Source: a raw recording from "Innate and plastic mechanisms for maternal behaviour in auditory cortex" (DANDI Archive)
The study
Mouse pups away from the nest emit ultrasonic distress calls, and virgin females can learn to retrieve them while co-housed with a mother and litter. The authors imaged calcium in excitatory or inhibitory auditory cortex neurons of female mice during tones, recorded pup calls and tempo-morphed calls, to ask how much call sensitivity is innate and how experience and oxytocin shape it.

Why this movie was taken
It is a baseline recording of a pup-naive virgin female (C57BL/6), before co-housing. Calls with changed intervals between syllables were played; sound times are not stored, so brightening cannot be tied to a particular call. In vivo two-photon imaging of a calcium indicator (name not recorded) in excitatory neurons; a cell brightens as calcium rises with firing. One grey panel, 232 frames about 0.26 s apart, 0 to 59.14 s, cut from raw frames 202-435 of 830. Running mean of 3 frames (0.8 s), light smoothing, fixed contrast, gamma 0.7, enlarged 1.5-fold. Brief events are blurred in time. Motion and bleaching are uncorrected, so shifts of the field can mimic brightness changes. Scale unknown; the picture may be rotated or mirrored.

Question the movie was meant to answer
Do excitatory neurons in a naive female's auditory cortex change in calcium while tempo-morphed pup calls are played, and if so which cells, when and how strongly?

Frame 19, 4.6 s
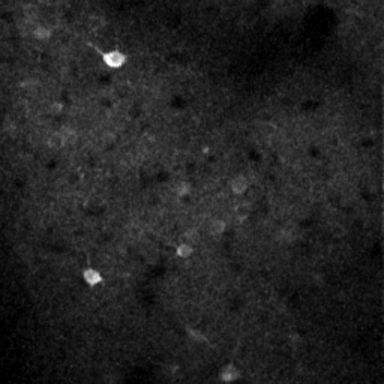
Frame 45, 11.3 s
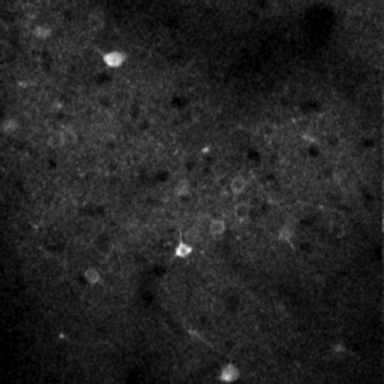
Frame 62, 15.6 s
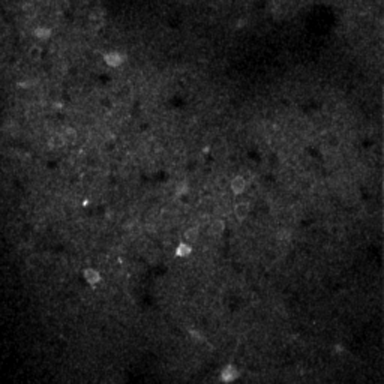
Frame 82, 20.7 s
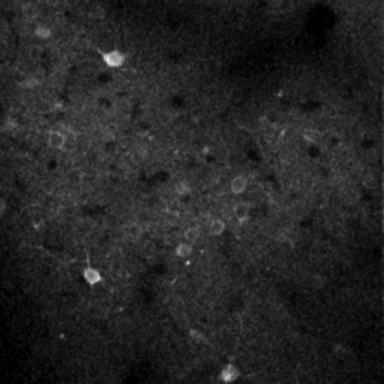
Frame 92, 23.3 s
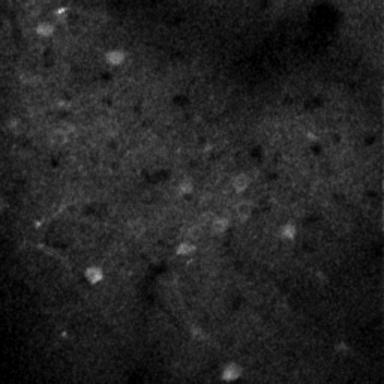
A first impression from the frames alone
The nucleus of the upper-left neuron seems to lag its cytoplasm at each calcium rise, then fill during decay. Seen: in rising-phase frames the soma has a bright rim around a dimmer centre (4.6, 20.2, 24.8, 38.7, 42.2, 48.9-49.2 s). In falling or low frames it is nearly uniform (2.3, 6.7, 11.3, 16.9, 28.7, 43.8 s). Known: when indicator is inside the nucleus, nuclear calcium usually follows cytoplasmic calcium more slowly. Inference: the ring at 24.8 s may mark the rise of a real burst rather than a new focal plane, which revises notes 8 and 10. It would also explain why this cell clears slowly and looks filled while other neurons keep dark nuclei. Limits: saturation hides peaks, and uneven out-of-focus light from the rim could mimic part of the effect.

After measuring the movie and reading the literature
Calcium enters a neuron's nucleus after its rim
In all 22 bursts measured in one mouse auditory cortex neuron (11 in each of two recordings), the outer rim brightened before the centre, where the nucleus probably lies, which fits the known slower calcium signal of sensors that have entered the nucleus.

What could not be tested comes first. There is no nuclear marker, the indicator is unrecorded, only one plane was imaged, and only processed frames are available. 'Nucleus' is therefore inferred from position and shape.

What is seen is solid for one cell. A large upper-left neuron fires repeated calcium bursts. The ratio of its centre to its rim fell at the steepest frame of the rise in 11 of 11 bursts here and 11 of 11 in the same cell in a second naive recording; three falls were small. At the same rim brightness the ratio is lower rising (0.86) than falling (1.23), although the difference shrinks at low brightness. A delayed copy of the rim plus direct rim light explains 0.93 of the centre's variance, against 0.65 for the rim alone and 0.75 with time reversed; shifted residuals never exceed 0.84. The fitted constant is 1.7 s, 2.2 s in the second recording. A clear peak delay of about 1 s was found in only one event. The dendrite keeps time with the rim, and rising minus falling images show a round dark centre in a bright crescent.

Could processing have made it? The 3-frame mean acts equally on rim and centre; simulated no-lag traces gained at most 0.008 in R2. Gamma was inverted and saturated frames dropped, which hides large peaks and nearly everything after frame 194. Several rises occur with 0.1-0.5 px movement. The ring at 24.8 s is probably a real rise too, but the field was moving then.

Other cells support it less evenly. Of 53 surveyed ROIs, 10 pass a strict test, two of them doubtful, with at least one in each of the five other movies; 36 show a weaker lag, 12 do not exceed the null and 4 fit better reversed. One clear ring cell shows no lag, another ring-like cell shows a small one, and centre filling does not predict the effect. So I claim the lag for this neuron and a minority of others, not for filled cells as a class.

The reader's added idea, that nuclear filling explains slow clearing, is mostly not supported: the rim itself decays over 2.3-4.9 s.

The likely explanation, slower nuclear calcium seen by indicator inside the nucleus, is familiar. PMC10060165 says nuclear signals are slower, and PMC9699699 reports slower events in nucleus-filled cortical neurons in vivo. PMC1950097 found no envelope delay, so the slow step itself is unexplained. The source paper could not be opened.

Verdict: a real, repeatable instance of a known property; a caution about whole-soma traces, not a discovery.

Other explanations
1. Plane shift at each rise (4%). For: drift from about frame 90 to 130 includes the 24.8 s ring. Against: rises at 17-19, 36-37, 76-79 and 165-166 occur with 0.1-0.5 px in-plane movement; same behaviour in rec_15981188. Axial movement was not measured directly.

2. Out-of-focus rim light over an empty nucleus as sole cause (4%). It contributes: the undelayed rim term has weight 0.44. Against: scattered light has no delay; a clear ring cell (35,51) shows no lag (R2 0.98 with or without the filter, p 0.065). But ring-like 15980753 (164,112) does show a small lag (0.956 to 0.983), so the control is one clean cell.

3. Saturation, gamma or averaging (1%). Gamma inverted, saturated frames excluded; no fixed nonlinearity gives two ratios at one rim brightness; no-lag simulated traces with the same 3-frame mean gained at most 0.008 in R2, against about 0.15-0.22 observed.

4. A surface-to-centre gradient in thick cytoplasm, without nuclear indicator (9%). The round edge in a check favours a nucleus; only a marker would settle it.

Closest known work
Nearest opened: PMC10060165 (jGCaMP8; passages) states that Ca2+ signals are slower in the nucleus and that GCaMPs without an export signal are fairly, not fully, nuclearly excluded. Same: direction of the effect. Differs: a methods remark citing other work. Left as new: only another example, with a measured rim-to-centre filter in one auditory cortex cell.

PMC9699699 (GCaMP-X; passages): nucleus-filled GCaMP6m neurons in mouse S1 in vivo, wider events and slower on/off rates. Differs: the passages read compare cells, not nucleus and rim within a cell.

PMC5904127 (passages): nuclear accumulation of GCaMP over weeks. No lag measurement in the passages read.

PMC1950097 (passages): counter-evidence on mechanism; in hippocampal neurons the nuclear envelope caused no measurable delay after uncaging.

PMC2262942 (passages): no match for nuclear or nucleus; not informative.

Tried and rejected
First crops missed the cell because of the label strip in the contact sheets; corrected in a check. Spearman of ratio with rise rate was weak (-0.18). Segment 173-192 could not separate forward from reversed models (both 0.957), and 110-157 only modestly (0.961 against 0.927). Peak time lagged clearly in only one event. In rec_15981188 the dimmest level-matched bin did not show the effect (1.15 rising, 1.12 falling). Survey of 53 ROIs: 12 not above the null, 4 better reversed, 3 with negative low-pass weight; no positive relation of fill to hysteresis; segmentation imperfect, p values uncorrected. 15980753 (145,267), called strong from hysteresis in a check, did not pass the strict test in a check. Pixel lag maps show late centres in controls too, so they are supporting only. Nuclear filling as the cause of slow clearing largely rejected.

